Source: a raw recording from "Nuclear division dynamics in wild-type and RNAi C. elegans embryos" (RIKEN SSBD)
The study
A collection of 3D time-lapse DIC recordings of early C. elegans embryos, either wild type or with one gene silenced by RNAi, made to measure nuclear division dynamics.

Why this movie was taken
It is one of the wild-type (N2) recordings in the collection, with no gene silenced; it was not selected for any particular event. Imaging is label-free DIC, so there are no fluorescent markers; contrast comes from differences in optical path, in grey. The six panels (three across, two down, in reading order) are six focal planes of the same embryo, 3.5 µm apart, spanning 17.5 µm from first to last, so a nucleus can pass from one panel to the next. Scale 0.158 µm per pixel. 180 frames, 40 s apart, from 0 to 119.3 min of recording; time since fertilisation is not recorded. Anterior is not marked. No stimulus is described. Each frame was shrunk and divided by its median brightness, so fine detail is reduced and overall brightness cannot be compared between frames. 17 frames are missing from this copy and are black; these gaps are not biological events.

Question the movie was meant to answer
When and where do nuclei divide in a wild-type early embryo, and how do their number, position and appearance change over time?

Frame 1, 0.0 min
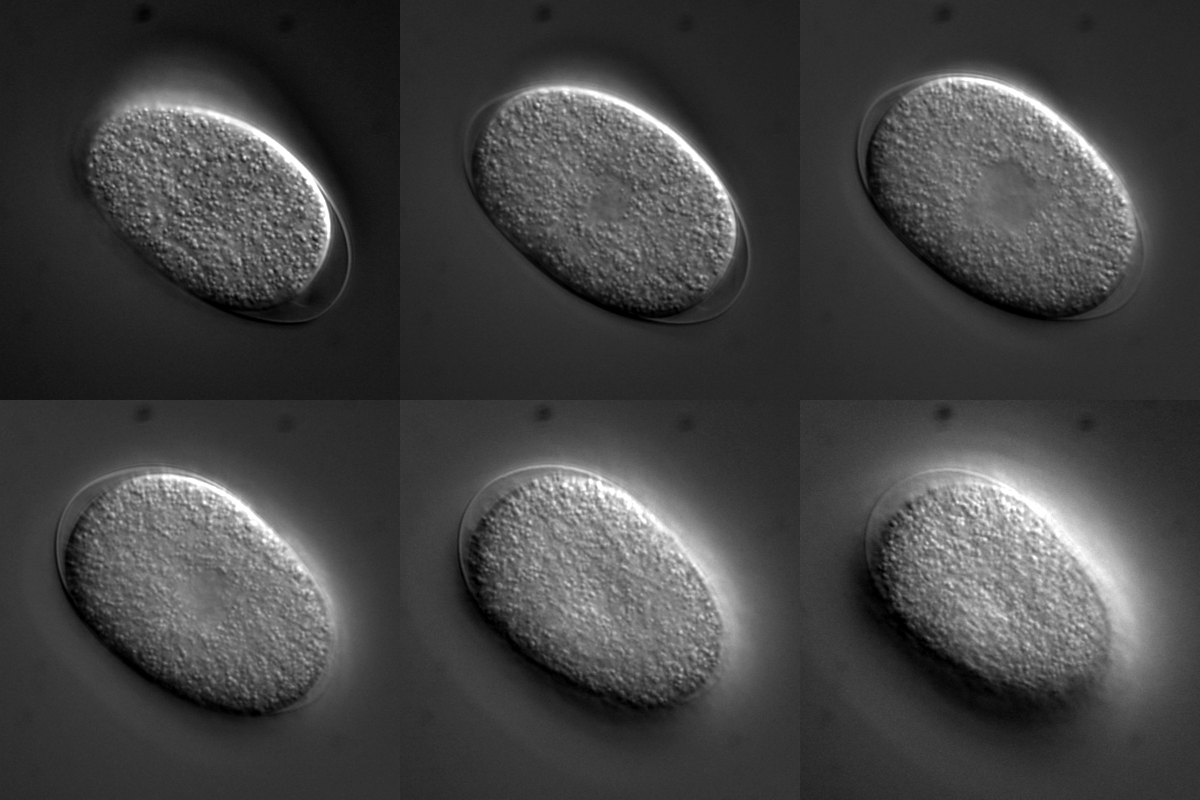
This is a single-celled wild-type *C. elegans* zygote inside its eggshell. Yolk granules and other organelles crowd the cytoplasm and give it a coarse DIC texture, while nuclei and spindles exclude them and appear as smooth areas. Known work shows how this cell normally proceeds: the egg and sperm pronuclei meet, move to the centre and rotate with their centrosomes onto the long axis. PAR proteins polarise the cortex, and stronger cortical pulling on the posterior side displaces the spindle, so that the first cleavage yields a larger anterior AB and a smaller posterior P1. Later divisions follow lineage-specific timing. With no gene silenced, this recording provides a baseline for when and where nuclei divide.

The zygote has not yet cleaved: no furrow or cell boundary crosses it in any plane. One granule-poor region lies near the cell centre, clearest in the third plane and fainter in the planes on either side. It has a ragged edge, without the crisp round outline of an intact nucleus, so the pronuclei have probably already met and the envelopes are breaking down as the first spindle assembles. Joined pronuclei lying slightly out of focus remain possible. Neither the spindle axis nor the anterior end can be assigned confidently yet.

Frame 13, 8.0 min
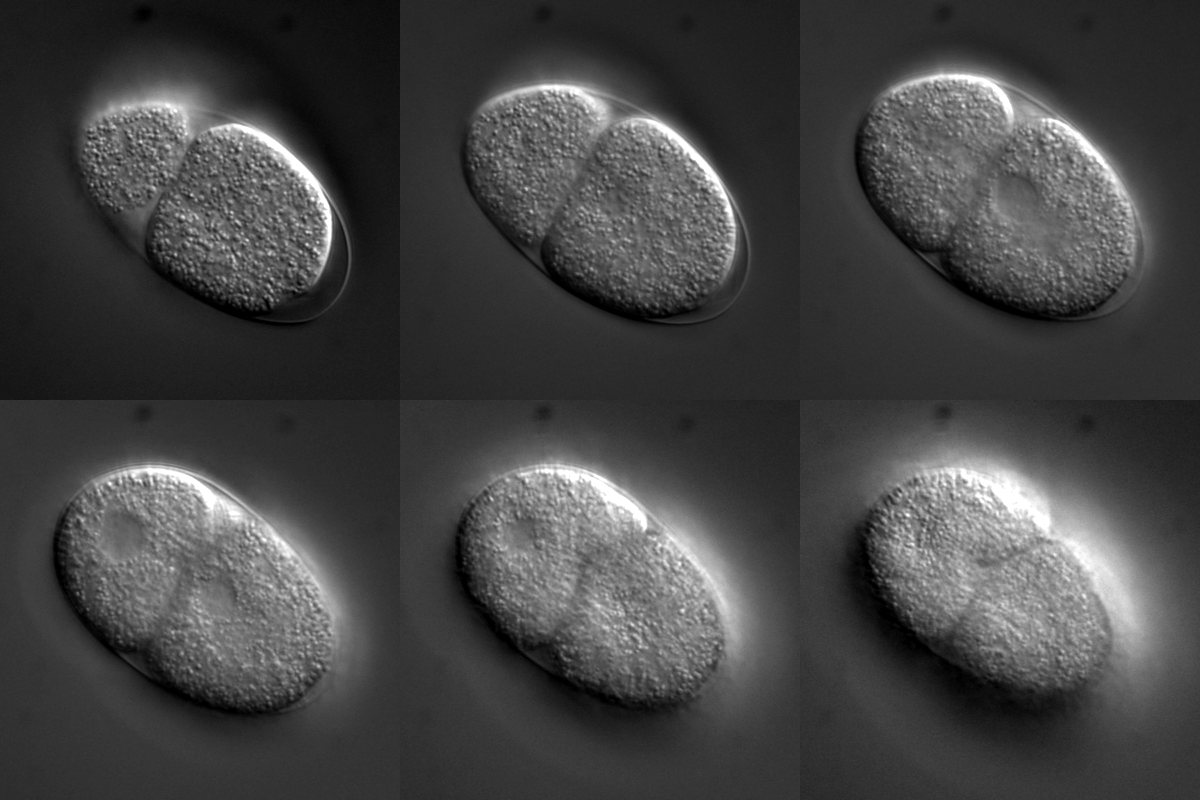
The zygote has completed its first mitosis and cytokinesis, and both daughters are now in interphase. The central clear region loses its compact form and becomes elongated and diffuse by 1.3–2.7 min, consistent with a spindle elongating along the long axis. The cortex then indents between 2.7 and 4.0 min, more deeply on one side at first, and a partition crosses most planes by 6.7 min. Furrowing this soon supports the earlier reading that the first mitosis was already beginning. Known work attributes the constriction to an actomyosin ring positioned by spindle and aster signals.

Smooth, round nuclei return between 6.7 and 8.0 min as the new envelopes exclude yolk granules. One nucleus is clearest in the third plane, close to the new boundary; its sister is clearest in the fourth and fifth, farther from it. The oblique partition makes relative cell size change with depth, but summed over the six planes the cell with the boundary-hugging nucleus is roughly a third larger than its sister. That makes it the better candidate for AB, although cells may extend beyond the imaged depth and size alone cannot settle it.

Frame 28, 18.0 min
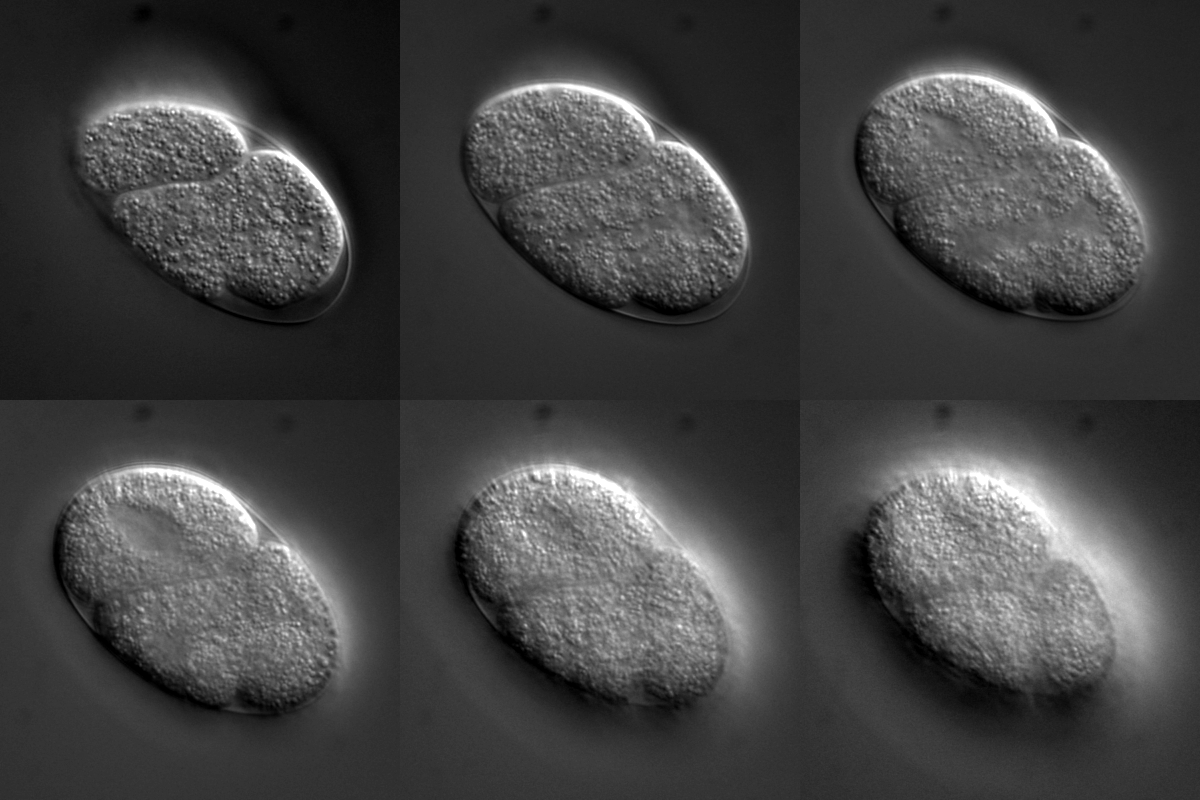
AB, the anterior daughter, enters mitosis first and is already cleaving, with P1 trailing behind it. Its nucleus leaves the shared boundary, enlarges and centres by 13.3 min. Granules then line up radially around a clear spot in the first plane, as expected for a growing aster. By 16.0 min the nuclear outline is ragged and much fainter, so the envelope has probably broken down, while the sister nucleus is still round. This order, known in wild type, identifies the early divider as AB and places P1 at the posterior end. It agrees with the early divider being the larger of the two cells.

By 18.0 min AB has lengthened obliquely around an extended clear zone, and its cortex is indented with a partial partition in the deepest plane. One AB end pushes posteriorly alongside P1 and tilts their boundary. The eggshell probably forces this skew as the spindle elongates. P1's clear region is now stretched and ragged, suggesting that it too has entered mitosis.

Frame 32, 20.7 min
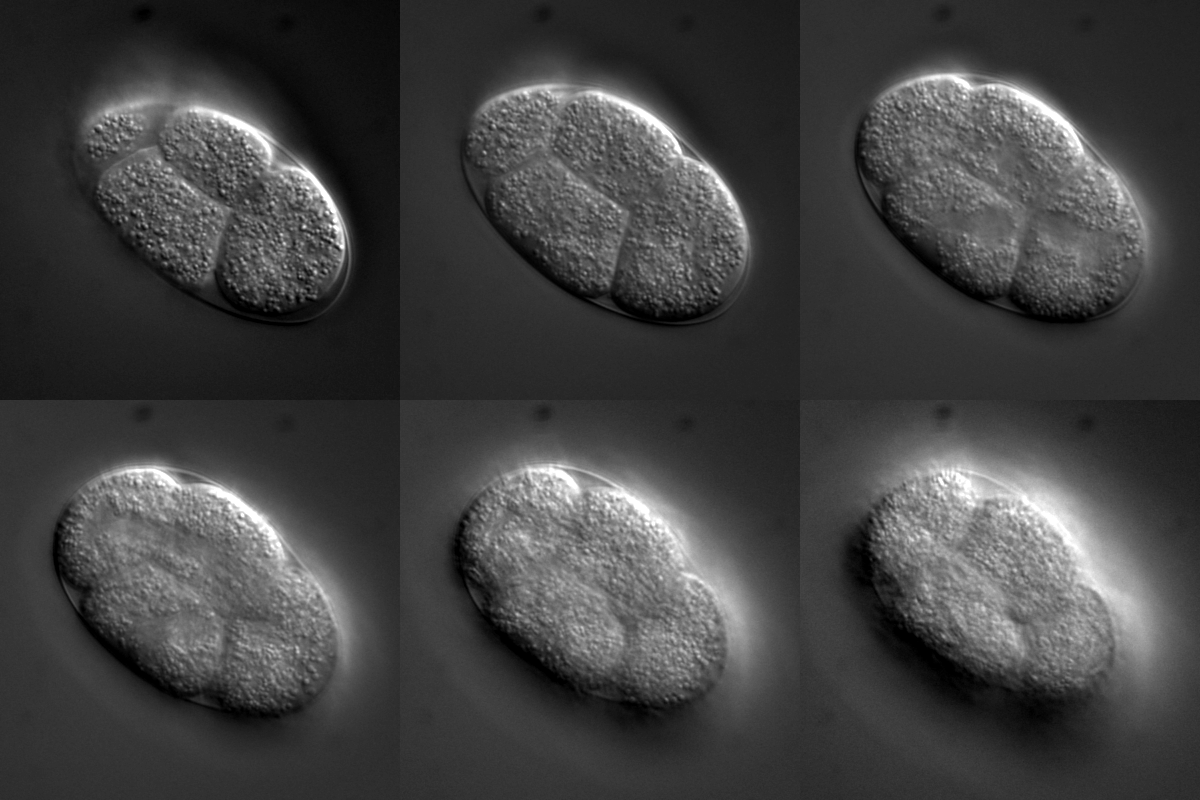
The embryo goes from two cells to an almost complete four-cell stage, with AB dividing about two minutes ahead of P1. AB's furrow runs inward from the outer cortex while the clear spindle zone still spans it at 18.7 min, and by 19.3 min a partition separates the daughters. Granule-poor areas then flank this boundary, probably where daughter nuclei are re-forming, although no crisp round envelope is clear yet.

P1 keeps an elongated clear zone along the embryo's long axis until 20.0 min, supporting the earlier reading that it was in mitosis. It then furrows within about 40 s: by 20.7 min a partition crosses the first planes, but middle planes show mainly an outer notch, so cleavage is probably unfinished.

The arrangement identifies ABa at the anterior end, P2 at the posterior end, ABp on the presumptive dorsal side and EMS on the ventral side. ABp touches P2 but ABa does not; in other work, this contact allows P2 to signal to ABp through Notch.

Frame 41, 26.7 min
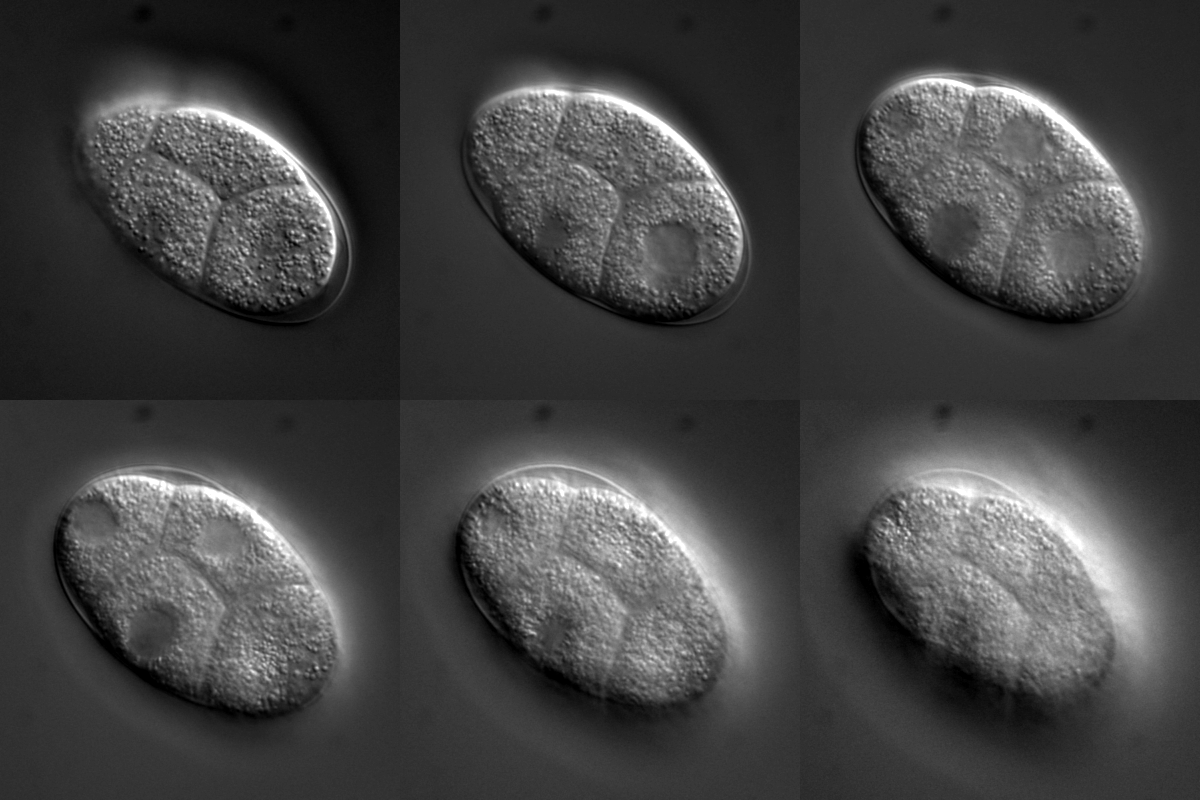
The embryo completes its four-cell stage and passes into interphase. P1's cleavage finishes between 21.3 and 22.7 min, as the partition reaches from the outer notch through the middle planes and separates P2 from EMS. Each cell then rebuilds one nucleus: pale zones are taking shape by 22.7 min, and smooth, round areas are clear in all four cells by 24.7 min, as the new envelopes exclude yolk granules and import material.

By 26.7 min the ABa and ABp nuclei are large, consistent with AB's lead, while P2's is smaller and lies near the posterior cortex. ABa's is clearest in the second and third planes, ABp's in the third and fourth. ABa's outline is slightly angular, perhaps an early sign of prophase, but no nucleus has clearly broken down.

The cells bulge apart until 25.3 min, then flatten together as the outer notches become shallow. Post-mitotic cortical relaxation and cadherin adhesion probably drive this. ABp and EMS keep a broad contact separating ABa from P2, supporting the earlier identities.

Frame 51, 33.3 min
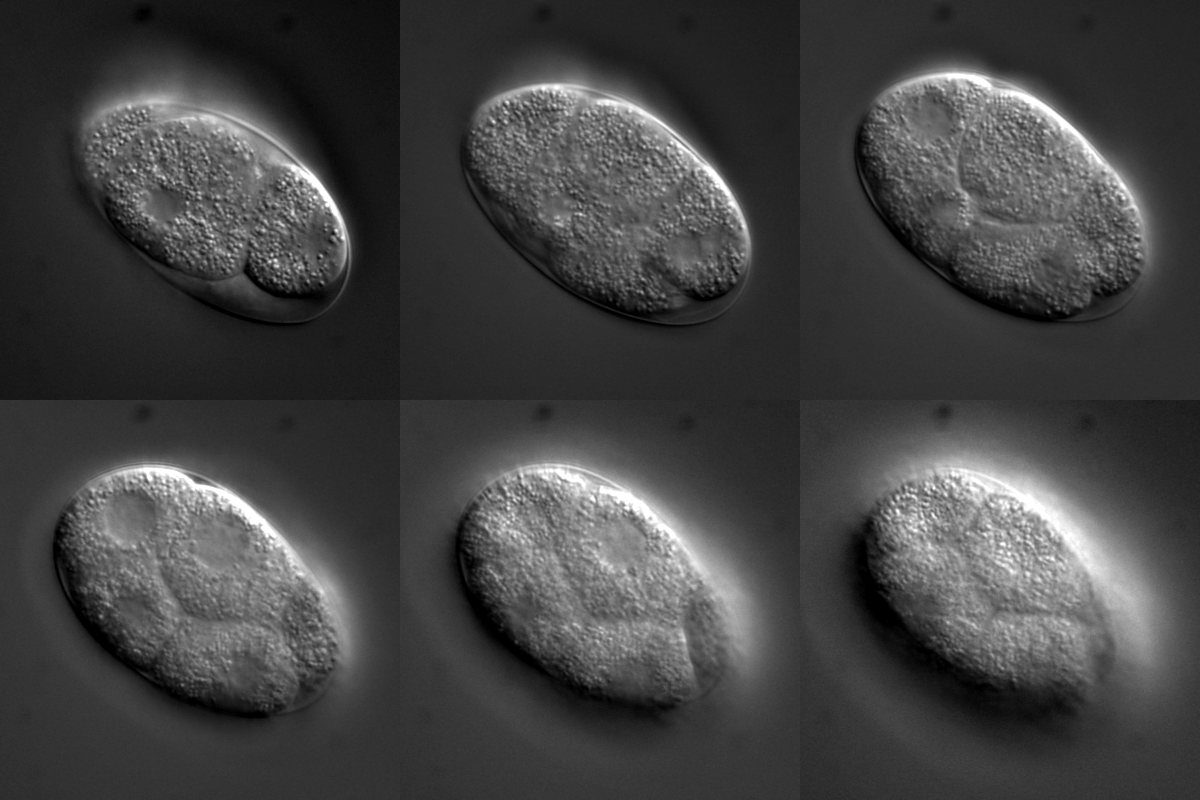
The two AB-derived cells, ABa and ABp, divide almost in synchrony, the second mitosis within the AB lineage, and begin producing four granddaughters of AB while EMS and P2 lag. Their nuclei shrink and lose their smooth outlines between 28.7 and 31.3 min, probably as the envelopes break down and spindles form; this fits the earlier suggestion of prophase. By 33.3 min new partitions and a deep surface cleft divide the anterior and AB-derived regions differently in the shallow and deep planes, so the divisions have a strong component through the focal depth. Known work places them roughly along the left–right axis, followed by a chiral skew of about 20° (PMC7394549), but handedness cannot be assigned here. Some furrows may be unfinished.

An apparent ABp daughter now spreads across the shallowest plane where EMS was visible. EMS's nucleus is clearest one plane deeper than before, enlarged and blurred at its edge, possibly nearing mitosis. P2's nucleus has grown but remains round, as expected for the slower germline lineage.

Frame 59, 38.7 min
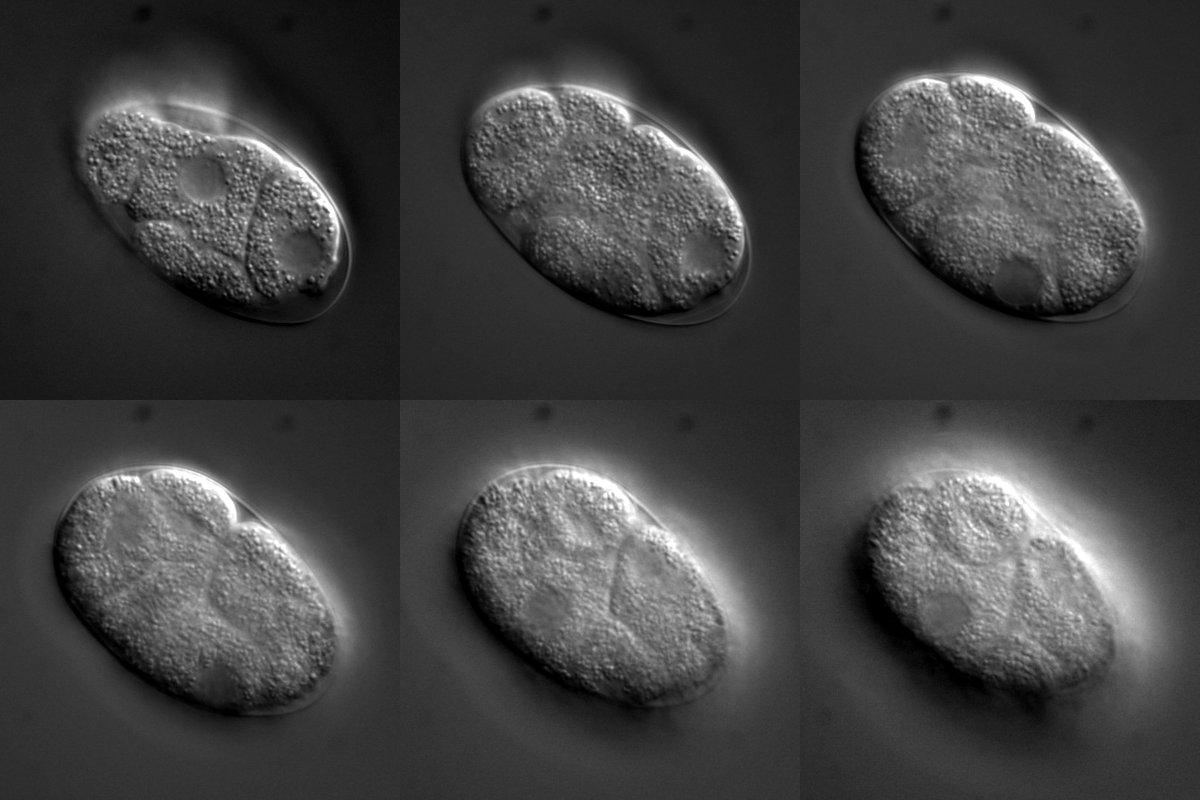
EMS, the ventral daughter of P1, divides along the anterior–posterior axis, taking the embryo to seven cells, and P2 begins its own mitosis right behind it. EMS's large nucleus is still visible at 34.0 min but fades by 35.3 min, as expected when the envelope breaks down, supporting the earlier suggestion of approaching mitosis. A new furrow notches its ventral cortex by 36.0 min and deepens sharply by 36.7 min. By 38.7 min a partition in the two deepest planes separates anterior MS from posterior E, and pale areas on either side are probably re-forming nuclei. In other work, Wnt and Src signals from P2 orient this spindle and induce E's gut fate.

The four AB granddaughters are in interphase, with smooth nuclei distributed through the depth. Neighbouring cells intrude around the shallowest one as its nucleus shifts ventrally, consistent with post-division skewing, though handedness remains unassigned. P2's nucleus is large and sharply round at 36.0–36.7 min, but by 38.7 min it is a ragged, stretched clear zone, so the germline precursor's envelope has probably broken down about three minutes after EMS's.

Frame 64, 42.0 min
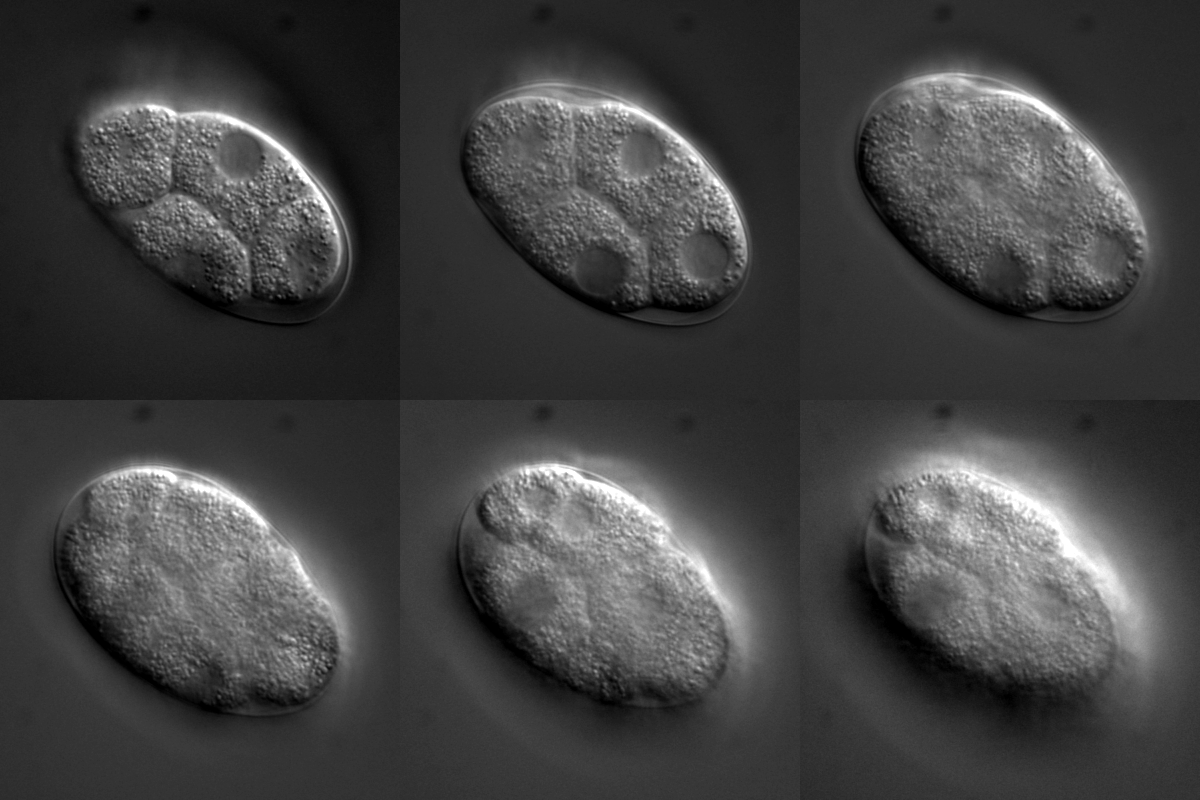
P2 divides, taking the embryo to eight cells, while the whole embryo turns about its long axis inside the eggshell. P2's ragged clear zone persists at 39.3 min; the posterior cortex then notches in the fourth plane by 40.0 min, and by 40.7–41.3 min a separate posterior cell fills the first two planes while a smaller, rounded one sits deep beside E. A pale nucleus re-forms in each by 41.3–42.0 min. The larger, shallow cell is probably C and the small deep one the germline cell P3; in other work P2 also divides unequally, leaving the smaller daughter as germline (PMC5571195).

Between 38.7 and 40.7 min, most abruptly between 39.3 and 40.0 min, nuclei on opposite sides change depth in opposite directions. A dorsal, ABa-side nucleus rises from the third plane to the second, while the shallow ABp-side nucleus moves toward the ventral edge and deepens into the second plane. Opposing movements argue against simple focus drift. The turn coincides with P2's cleavage, so changing cell contacts may drive it, perhaps helped by slight compression. The shallow planes now give a more dorsal view. The AB nuclei remain smooth and round, as expected in interphase.

